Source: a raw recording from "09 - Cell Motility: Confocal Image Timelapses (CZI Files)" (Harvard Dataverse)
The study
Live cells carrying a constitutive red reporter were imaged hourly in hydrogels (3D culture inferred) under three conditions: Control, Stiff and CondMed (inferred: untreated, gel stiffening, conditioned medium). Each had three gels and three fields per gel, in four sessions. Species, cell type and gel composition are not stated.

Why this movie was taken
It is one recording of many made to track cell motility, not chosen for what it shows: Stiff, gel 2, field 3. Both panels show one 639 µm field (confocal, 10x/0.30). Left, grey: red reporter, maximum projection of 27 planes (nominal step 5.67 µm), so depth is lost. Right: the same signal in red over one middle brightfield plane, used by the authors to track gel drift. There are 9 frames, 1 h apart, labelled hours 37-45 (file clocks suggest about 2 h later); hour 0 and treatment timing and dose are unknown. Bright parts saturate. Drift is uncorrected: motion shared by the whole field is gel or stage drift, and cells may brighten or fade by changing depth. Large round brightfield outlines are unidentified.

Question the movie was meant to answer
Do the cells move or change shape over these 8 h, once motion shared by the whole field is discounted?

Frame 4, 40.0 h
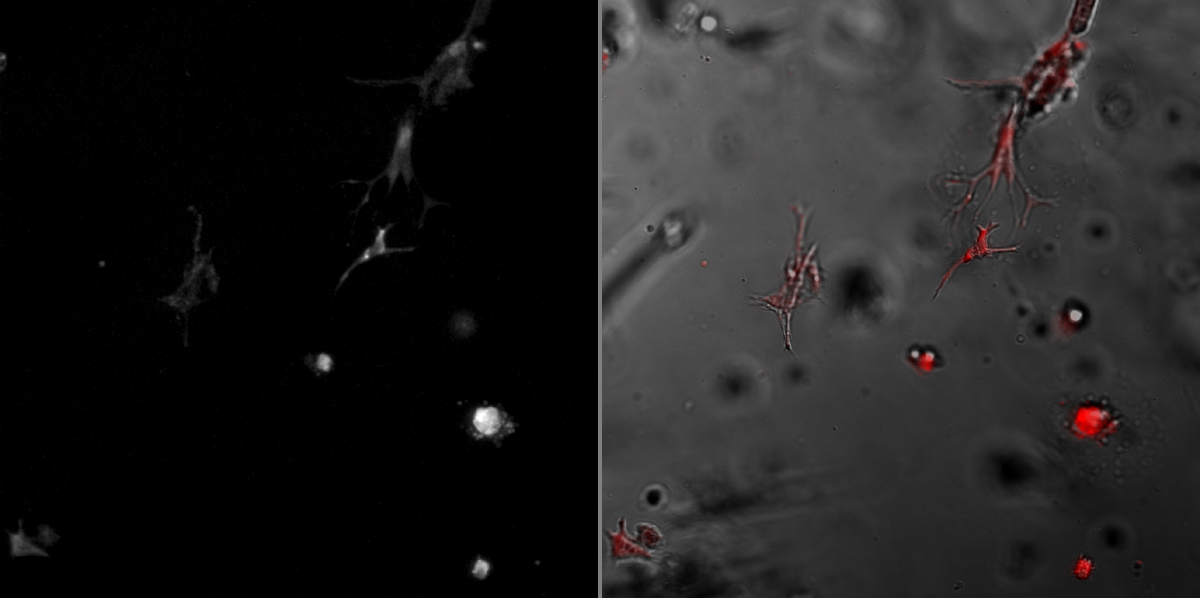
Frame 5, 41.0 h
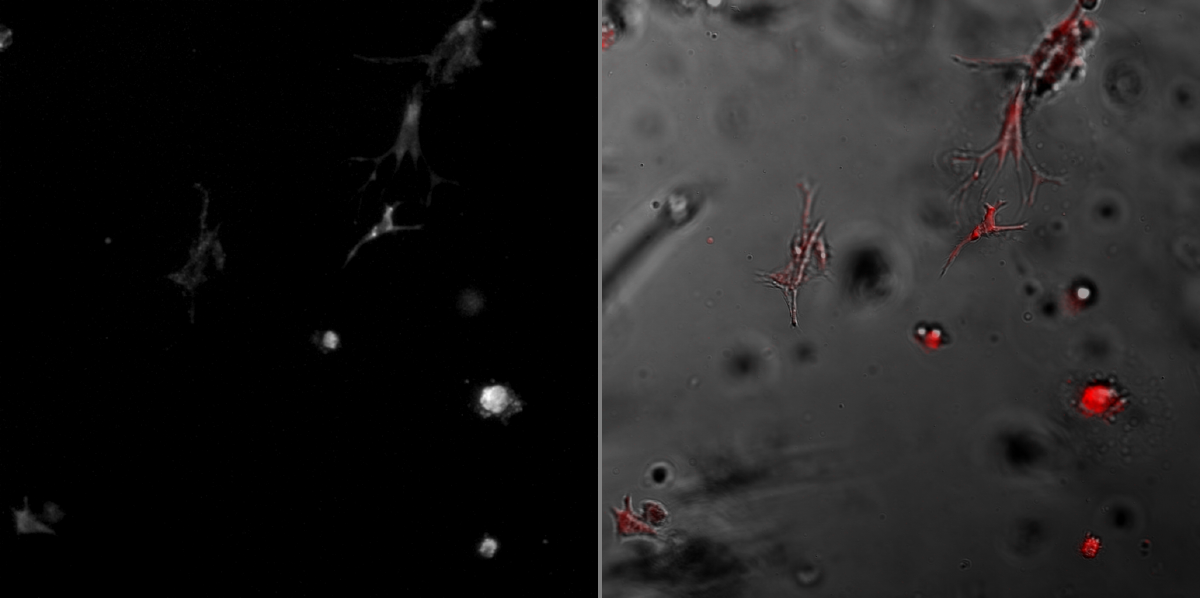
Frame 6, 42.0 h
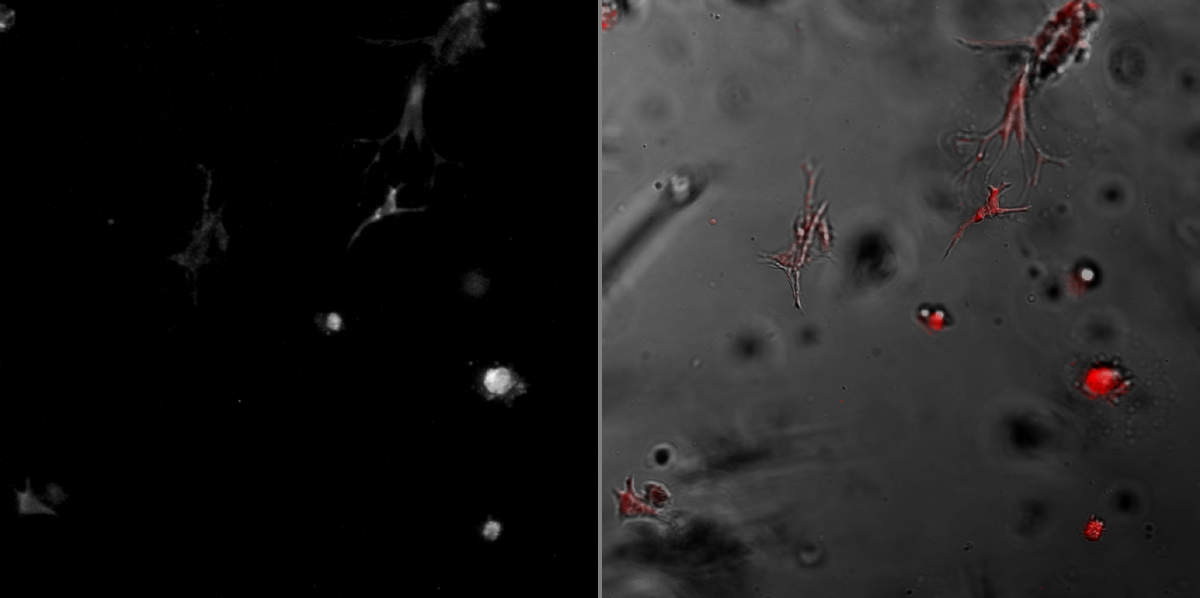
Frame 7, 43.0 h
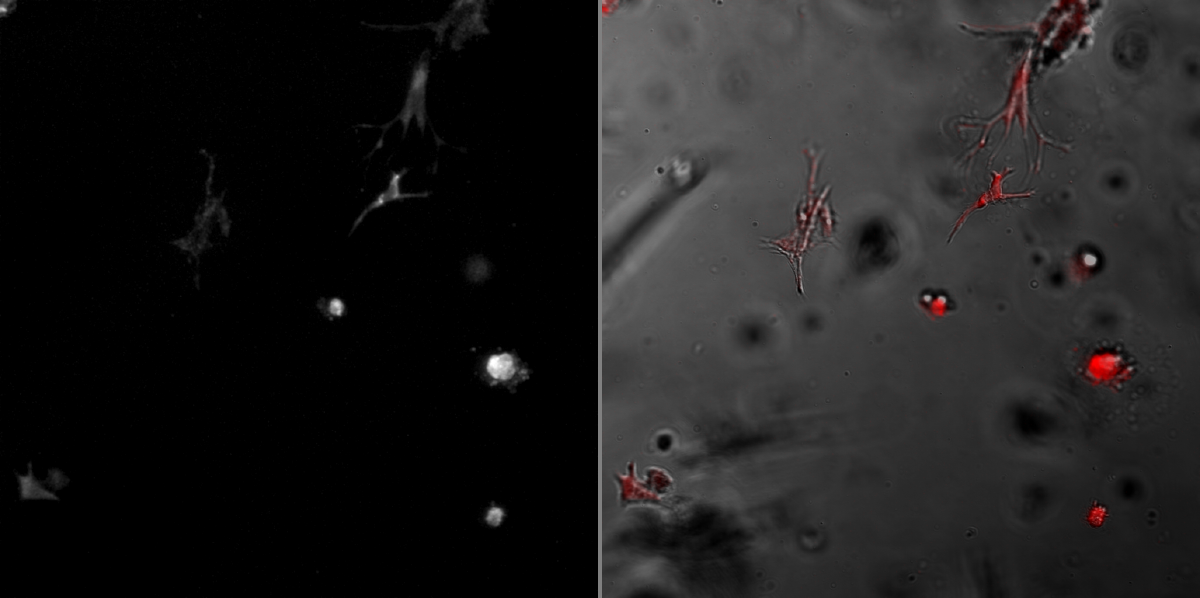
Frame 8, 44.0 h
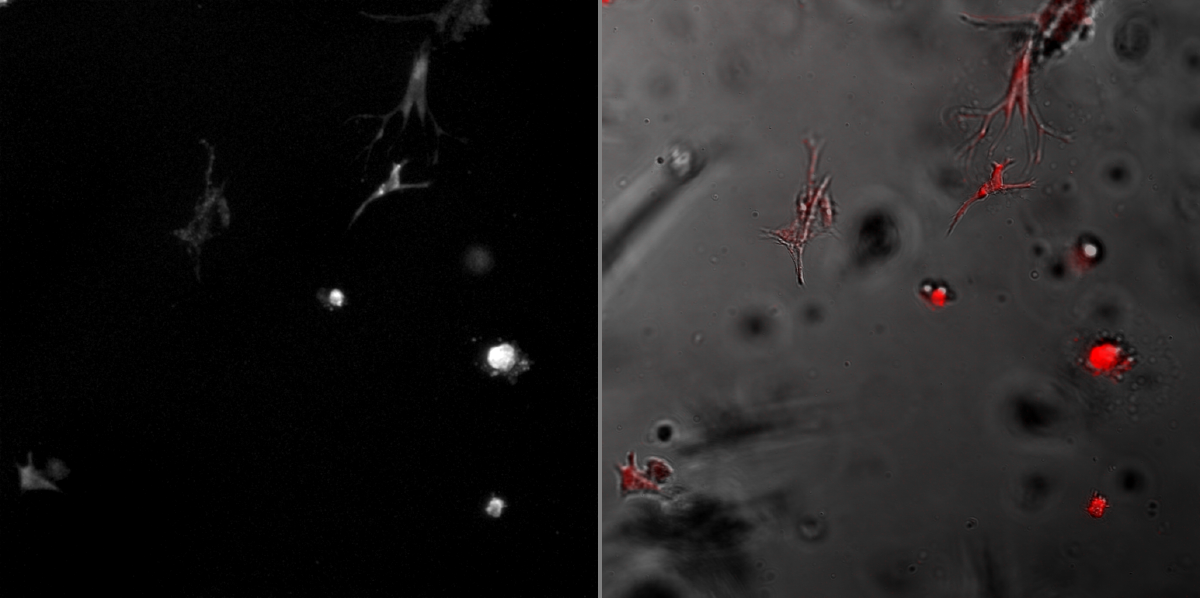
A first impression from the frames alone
A fork slides about 8 µm toward the trunk while the tip beyond it stays fixed in the gel. Seen: after removal of shared drift, the base of the outer branch swings toward the trunk, mostly between 41 and 43 h, then nearly stops. The tip holds and the branch becomes straight. It is the clearest cell-specific event in a field where no cell body migrates. Known: in neurites, branch points shift when tensions in the three segments stop balancing (PMC5478281). Inference: an adhesion at the fork may have let go, so the fork moved to a new balance point. Withdrawal of membrane without extra tension would look similar.

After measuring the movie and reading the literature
A cell's fork slides back while tips hold
In one branched cell in a gel, one of two measured forks slid about 6-8 micrometres back toward the thick part of the cell within two hours, while the ends of its two branches stayed nearly in place and the branches straightened.

The cause cannot be tested in this file: depth is lost, frames are an hour apart, and neither adhesion nor tension was recorded. What follows is one event, at one of two forks measured in one arbor.

At the lower end of a chain of red cells a trunk divides into fine branches. One carries a small triangular web from which two arms run to separate ends. The web keeps its place from 37 to 40 h. Its outer arm then begins to swing; most motion falls between 41 and 43 h, and the arm's base has nearly stopped by 43 h. In those two hours the web moves 6-7 µm by red measures, less (3.9 µm) by a brightfield template that fits poorly as the shape changes. By 45 h the estimates spread from 9 to 13 µm. The lower end holds to within 0.4 px over 41-43 h; the outer end holds to 0.5 px in brightfield but shifts 1.6 px outward in red. Both arms become straight. Gel features beside the fork mostly move less than 1 px and wider ones up to about 1.5 px; two out-of-focus patches move slightly more, in the opposite direction. The second fork moves 0.2-1.3 px. A slow upward creep of trunk and second fork over the eight hours is real but too small during the event. Brightfield shows the motion in a single plane, so projection and clipped red did not create it. The first reader's observation stands.

The explanation does not stand as firmly. The reader proposed that an adhesion let go and the fork found a new balance point. In the flat image the fork moved away from the point where three equally tense arms would settle, and the tree lengthened by about 3 µm, whichever base point was used. That favours a pull or withdrawal on the trunk side. But if the parts differ in depth by an unseen 8 µm or so, the probability of real lengthening drops to 0.76 and the test no longer decides. Web withdrawal without tension, and separation of two strands in the stem, also remain. The strand-length changes are small beside their error, and red dimming of the web is limited by the clipped black level. The fork comes to rest beside a steady refractile spot, a single coincidence.

None of five other movies showed a clear repeat, though the measurement was not run there and two were seen in only five frames. Nothing follows about stiffening.

The record does not mention the event and no paper was found. The nearest work opened, PMC5478281, describes branch-point shifts and unzippering in axons. Only the setting is new here. The raw stack, then minute-scale imaging with arm cutting, would decide.

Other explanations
1. Withdrawal of web membrane or cytoplasm without extra tension: about 35%, overlapping the best explanation. For: web red relative to trunk 0.067 to 0.046 (f5-f7), outer-branch red 410 to 619. Against: clipped black level makes these ratios unreliable, and straightening suggests some tension.
2. Unzippering of two strands in the stem: about 15%. For: outer strand path -2.6±2.1 µm, lower -2.0±1.6 µm in f5-f7; -5.3±1.9 and -1.3±1.7 µm to f9. Mostly near or within error. Against: strands unresolved, and the start is a filled web.
3. Release of an adhesion at the fork: about 20%, overlapping the others; no adhesion marker.
4. Gel strain or trunk displacement: about 5% as main cause. Slow shared upward creep is real (trunk crotch about 5 px over 8 h) but only about 1 px in f5-f7.
5. Focus or tilt in depth: about 5% as sole cause; brightfield neighbours hold, but depth is untested.
6. Pinning at the refractile spot: one coincidence, untested.

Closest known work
Nearest: PMC5478281 (opened at matching passages): mouse olfactory axons on a flat substrate. It states that tensions at a free three-way junction sum to zero and that breaking the balance shifts the branch point quickly, citing Condron and Zinn 1997 (not opened); it shows zippering and unzippering vertices, and says entanglement may stop unzippering. Same: a vertex shifts between held segments. Differs: neuronal, 2D, forces measured; here an unidentified cell in gel, a filled web, no forces. Left as new: only the setting, one example.
PMC2764386 (opened at passages): fibroblasts in 3D collagen extend and retract protrusions without locomotion. Same: on-the-spot retraction in gel. Differs: no fork tracked between fixed tips in the passages read.
PMC5893312 (opened): branched 3D cancer-cell protrusions (abstract); no match for 'retract', 'branch point' or 'junction'.
PMC6863396 and PMC4699001: search openings only.

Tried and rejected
Whole-field drift as cause: rejected using local gel and the left fork. Whole-arm retraction: rejected, ends nearly hold. Release to an equal-tension minimum: disfavoured in projection, but undecided once depth is allowed to vary. Force-balance angles as proof of tension: rejected. Red intensity as proof of material flow: weak. Left gel dots in red have no usable signal (correlation about 0.35-0.53). Two scripts gave no result.

